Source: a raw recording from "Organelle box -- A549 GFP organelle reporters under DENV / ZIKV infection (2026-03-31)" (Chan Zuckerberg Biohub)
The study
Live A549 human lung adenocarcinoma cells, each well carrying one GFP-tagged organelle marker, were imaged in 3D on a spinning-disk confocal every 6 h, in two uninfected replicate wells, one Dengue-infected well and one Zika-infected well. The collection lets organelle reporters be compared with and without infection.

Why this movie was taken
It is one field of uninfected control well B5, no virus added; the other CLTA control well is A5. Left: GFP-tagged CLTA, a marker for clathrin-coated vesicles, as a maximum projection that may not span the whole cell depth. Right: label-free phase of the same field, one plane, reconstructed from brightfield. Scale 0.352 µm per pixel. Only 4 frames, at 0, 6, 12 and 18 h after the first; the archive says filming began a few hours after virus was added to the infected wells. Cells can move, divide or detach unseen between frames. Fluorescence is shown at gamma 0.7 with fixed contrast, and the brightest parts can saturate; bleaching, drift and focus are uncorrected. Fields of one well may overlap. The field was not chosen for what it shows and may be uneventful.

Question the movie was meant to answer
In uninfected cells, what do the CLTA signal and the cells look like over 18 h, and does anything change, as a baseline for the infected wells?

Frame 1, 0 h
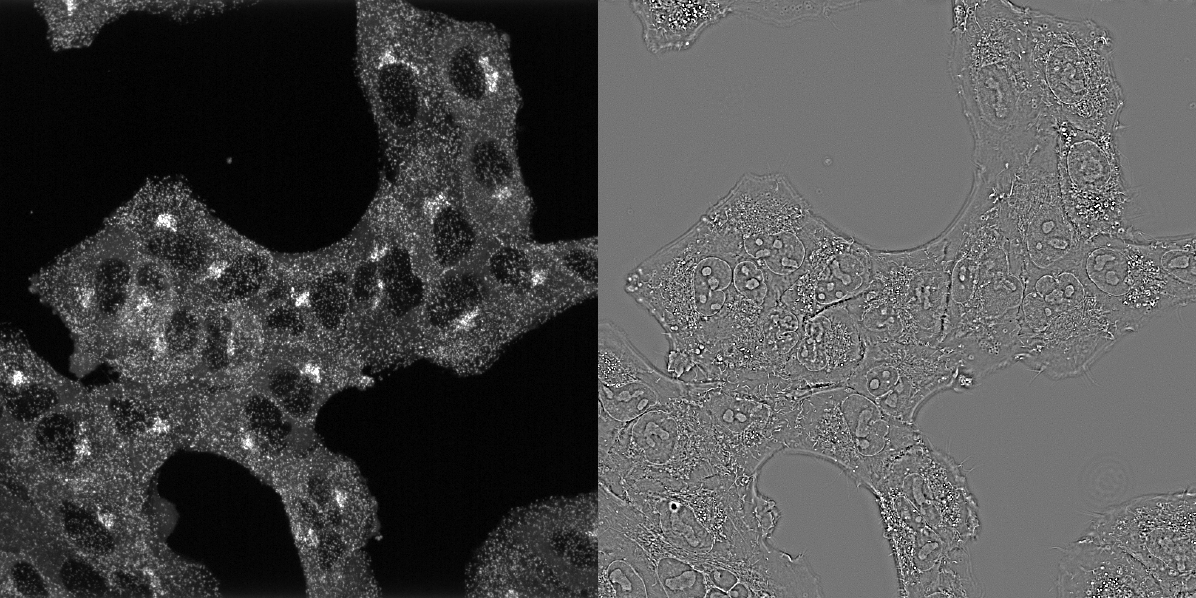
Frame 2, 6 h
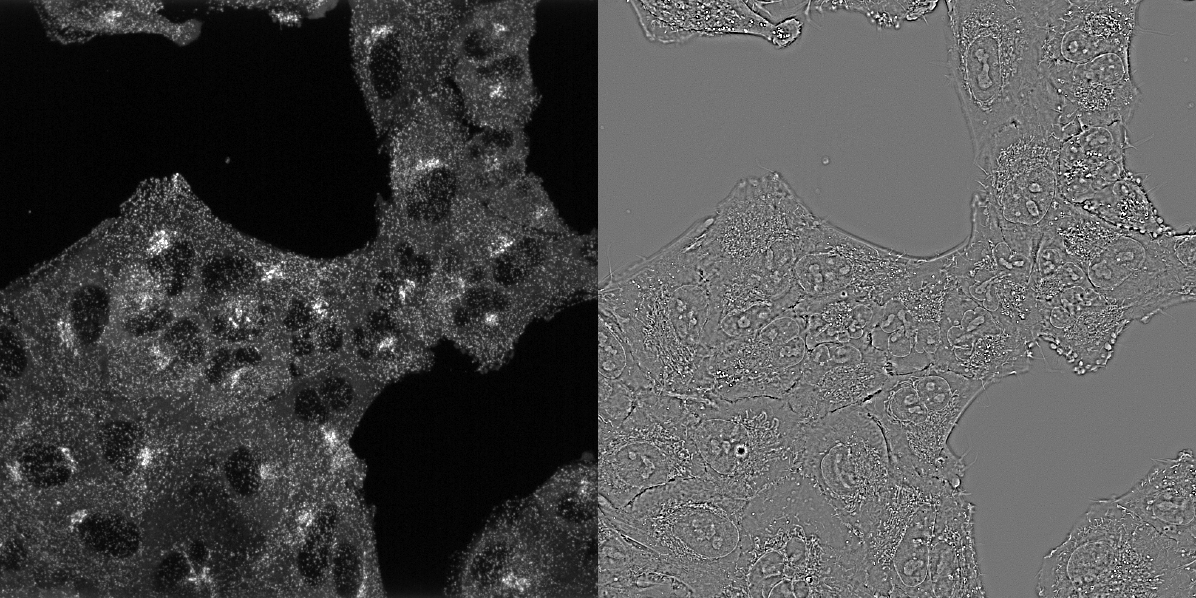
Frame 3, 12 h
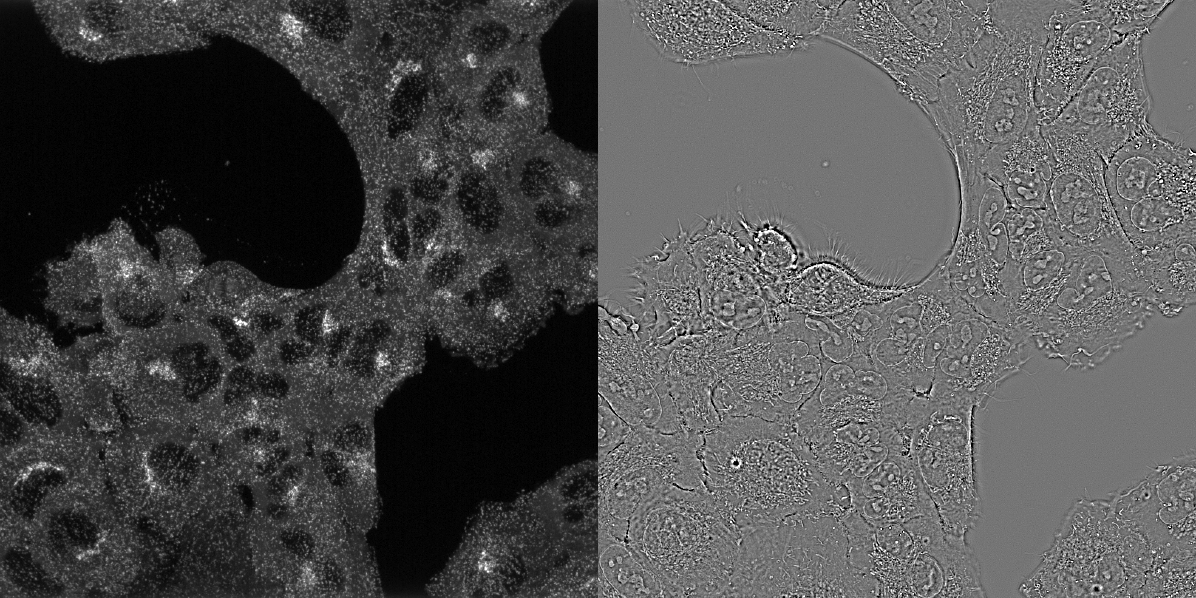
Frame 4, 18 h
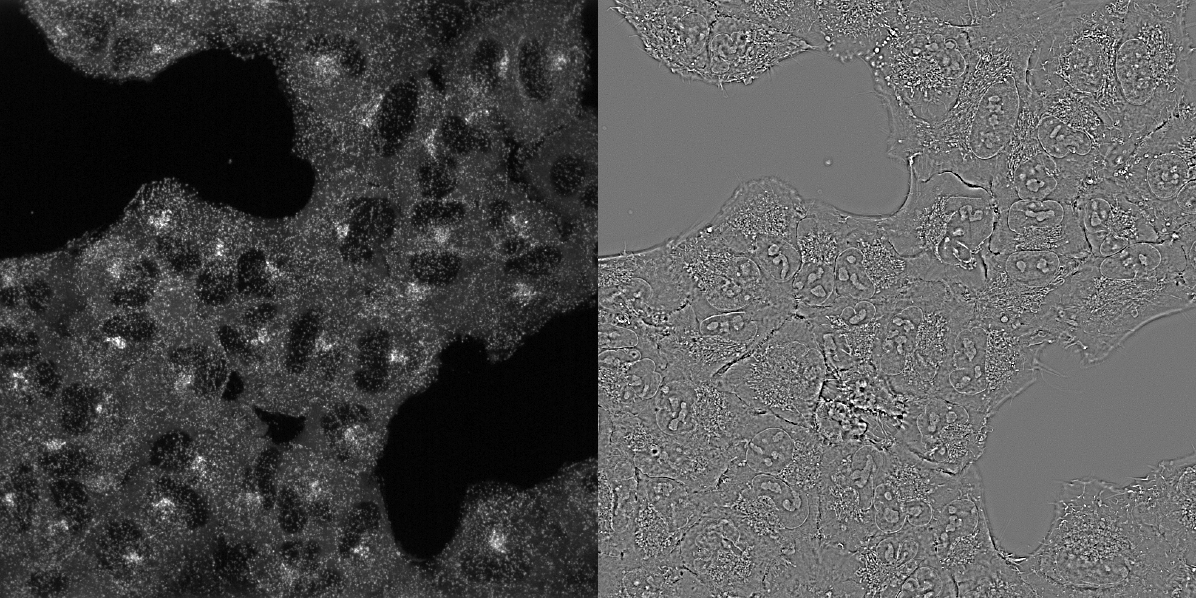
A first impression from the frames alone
CLTA puncta remain on ground the cells have just vacated. At 12 h discrete CLTA puncta lie beyond the retracted edge, where cells lay at 6 h and where phase shows retraction fibres. Bare ground never covered in these frames lacks them. Membrane-bound clathrin normally uncoats within about a minute, so puncta outside the cell body suggest long-lived coats such as flat plaques at adhesions, clathrin held in tethers, or shed membrane. The puncta and their restriction to vacated ground are seen; their identity is inferred. By 18 h cells cover the area again, so their fate is hidden.

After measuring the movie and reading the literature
Clathrin spots stayed where one cell edge withdrew
When one edge of a sheet of human lung cells drew back, 35 tiny spots of tagged clathrin were left on the bared ground, and more of them than chance allows line up with clathrin spots seen under the cells six hours earlier (16 of 35) and six hours later (22 of 35).

What cannot be tested comes first. This record has no z-stack, no membrane, adaptor or integrin marker, no unlabelled cells and nothing between six-hourly frames. What the spots are, whether they connect to a cell and how long they spent outside one remain unknown.

Clathrin coats are usually brief structures on the inner face of a living cell's membrane, so clathrin-marked spots beyond a cell edge deserve a check. At 12 h a lobe of the main island has withdrawn, and the ground it covered carries puncta: 47 on vacated ground against 3 on a tenfold larger uncovered area, an excess in every distance-matched ring, with near-background darkness between them. The observation is confirmed for this retraction.

The first reader thought their later fate hidden. It is partly recoverable. After correcting for drift measured on two static particles, 22 of the 35 puncta in the bay coincide with a punctum under the returned cells at 18 h (7.2 expected), and 16 of 35 with one under the lobe at 6 h (7.6 expected; moderate, as one finer test found equal counts at unrelated shifts). Nine match both times, 1.6 by pure chance but no more than independent matching predicts. In-cell puncta near edges match only slightly above chance, and no compact group of 35 in 8,000 draws reached 22. Brightness does not carry over, 0 h is not significant, and six puncta match neither time.

The best reading, about even odds, is substrate-anchored clathrin lattices left in fibres or remnants. Shed membrane overlaid by returning cells is close behind, since a maximum projection would superpose it on them and so could produce the 18 h match. Projection could not create the puncta on bare ground at 12 h, though it hides their depth. Only 5 of 30 puncta away from the edge have a clear phase signal, so the link to fibres is weak.

Other movies show a sparse version: 10 of 22 retraction patches hold at least one punctum, and vacated ground exceeds uncovered ground in 5 of 5. A dense cluster occurs in 1 of 27 patches. Six of 36 fields were seen, so its frequency is uncertain.

The record does not mention this. The nearest paper opened, PMC10920918, shows integrin adhesions staying outside C2C12 cells and being re-used, but clathrin leaving them in mitosis and returning on respreading. What is left as new is one A549 case of clathrin signal remaining outside the cell body. Fast TIRF through a retraction with AP2, β5 integrin and a membrane marker, plus unlabelled cells, would decide it.

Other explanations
1. Shed, surface-stuck membrane carrying GFP-CLTA, overlaid by cells at 18 h: 0.27. For: a maximum projection would superpose it; 12 h signal (10.1) is not far below 18 h (15.1, null sd 2.3). Against: 16 of 35 positions already match before retraction, though material already under the cell would do the same.
2. Short-lived coated pits caught in tethers just before the frame: 0.13. For: 6 h sampling; puncta dimmer than in-cell ones (8.7 against 34). Against: 22 of 35 match 6 h later.
3. Autofluorescent or cell-deposited debris: 0.09. For: two persistent off-cell particles glow in GFP, one with a phase signal of only 3.6 sd, so debris need not show in phase; no unlabelled control. Against: 7 puncta in 248,255 px of uncovered ground deeper than 10 px, against 43 in 7,865 px vacated.
4. Thin living lamella: 0.01; background between puncta is 6 against 5.
5. Noise, hot pixels, display: excluded as the source of the enrichment. Gamma 0.7 makes dim puncta easier to see but treats both kinds of ground alike.

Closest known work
PMC10920918 (passages opened), nearest. Same: αVβ5 adhesions and fibres stay outside rounded or migrating cells, and cells respread over the same sites. Differs: in C2C12, clathrin dissociated completely from external adhesions in mitosis and re-associated on respreading; migratory fibres had hardly any AP2. Left as new: CLTA puncta outside the cell body in one A549 retraction, with positions matching puncta before and after.
PMC2731173 (passages opened): long-lived plaques on the adherent surface, followed over minutes under cells; not left behind.
PMC10225744 (passages opened): reticular adhesions form at flat lattices; their disassembly is coupled to migration. No left-behind clathrin in passages read.
PMC10431708 (passages opened): fibroblast tracks with β5 integrin; following cancer cells build clathrin/AP2 structures on them. There the clathrin belongs to the follower.
PMC9234671 (passages opened): summarises β5 in retraction fibres and flat lattices.
PMC7614879 (passages opened): retraction fibres as memory of shape; no clathrin in passages read.
PMC6148028: opened, four terms, no match; abstract read in search.
PMC11473597, PMC9786993: migrasomes, abstracts only.
PMC6605790: not available.

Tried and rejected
Noise, hot pixels, residual lamella and edge blur rejected. My first report said the 6 h and 18 h matches came from different halves; the fuller test shows positive signal in both halves at both times, so that statement is corrected. It also said most puncta lack a phase particle without a count; the count is 25 of 30. 'A stable subset' is dropped: 9 of 35 match both times, as independence predicts (10.1). Persistence to 0 h is not established. Lobe puncta from 6 h to 18 h directly: 27.9% of 104 against 20.0% (sd 4.2), weak. The brightest 20% of edge puncta gave mixed results: 29.0% against 21.3% for 12 to 18 h, 19.7% against 21.4% for 6 to 12 h. A rounded neighbour at x 225, y 285 looks metaphase-like, but its own bared zone has only 1.7 puncta per 100 µm² against 9.5 in the lobe, and the lobe's owner cannot be identified, so no mitotic story is claimed.

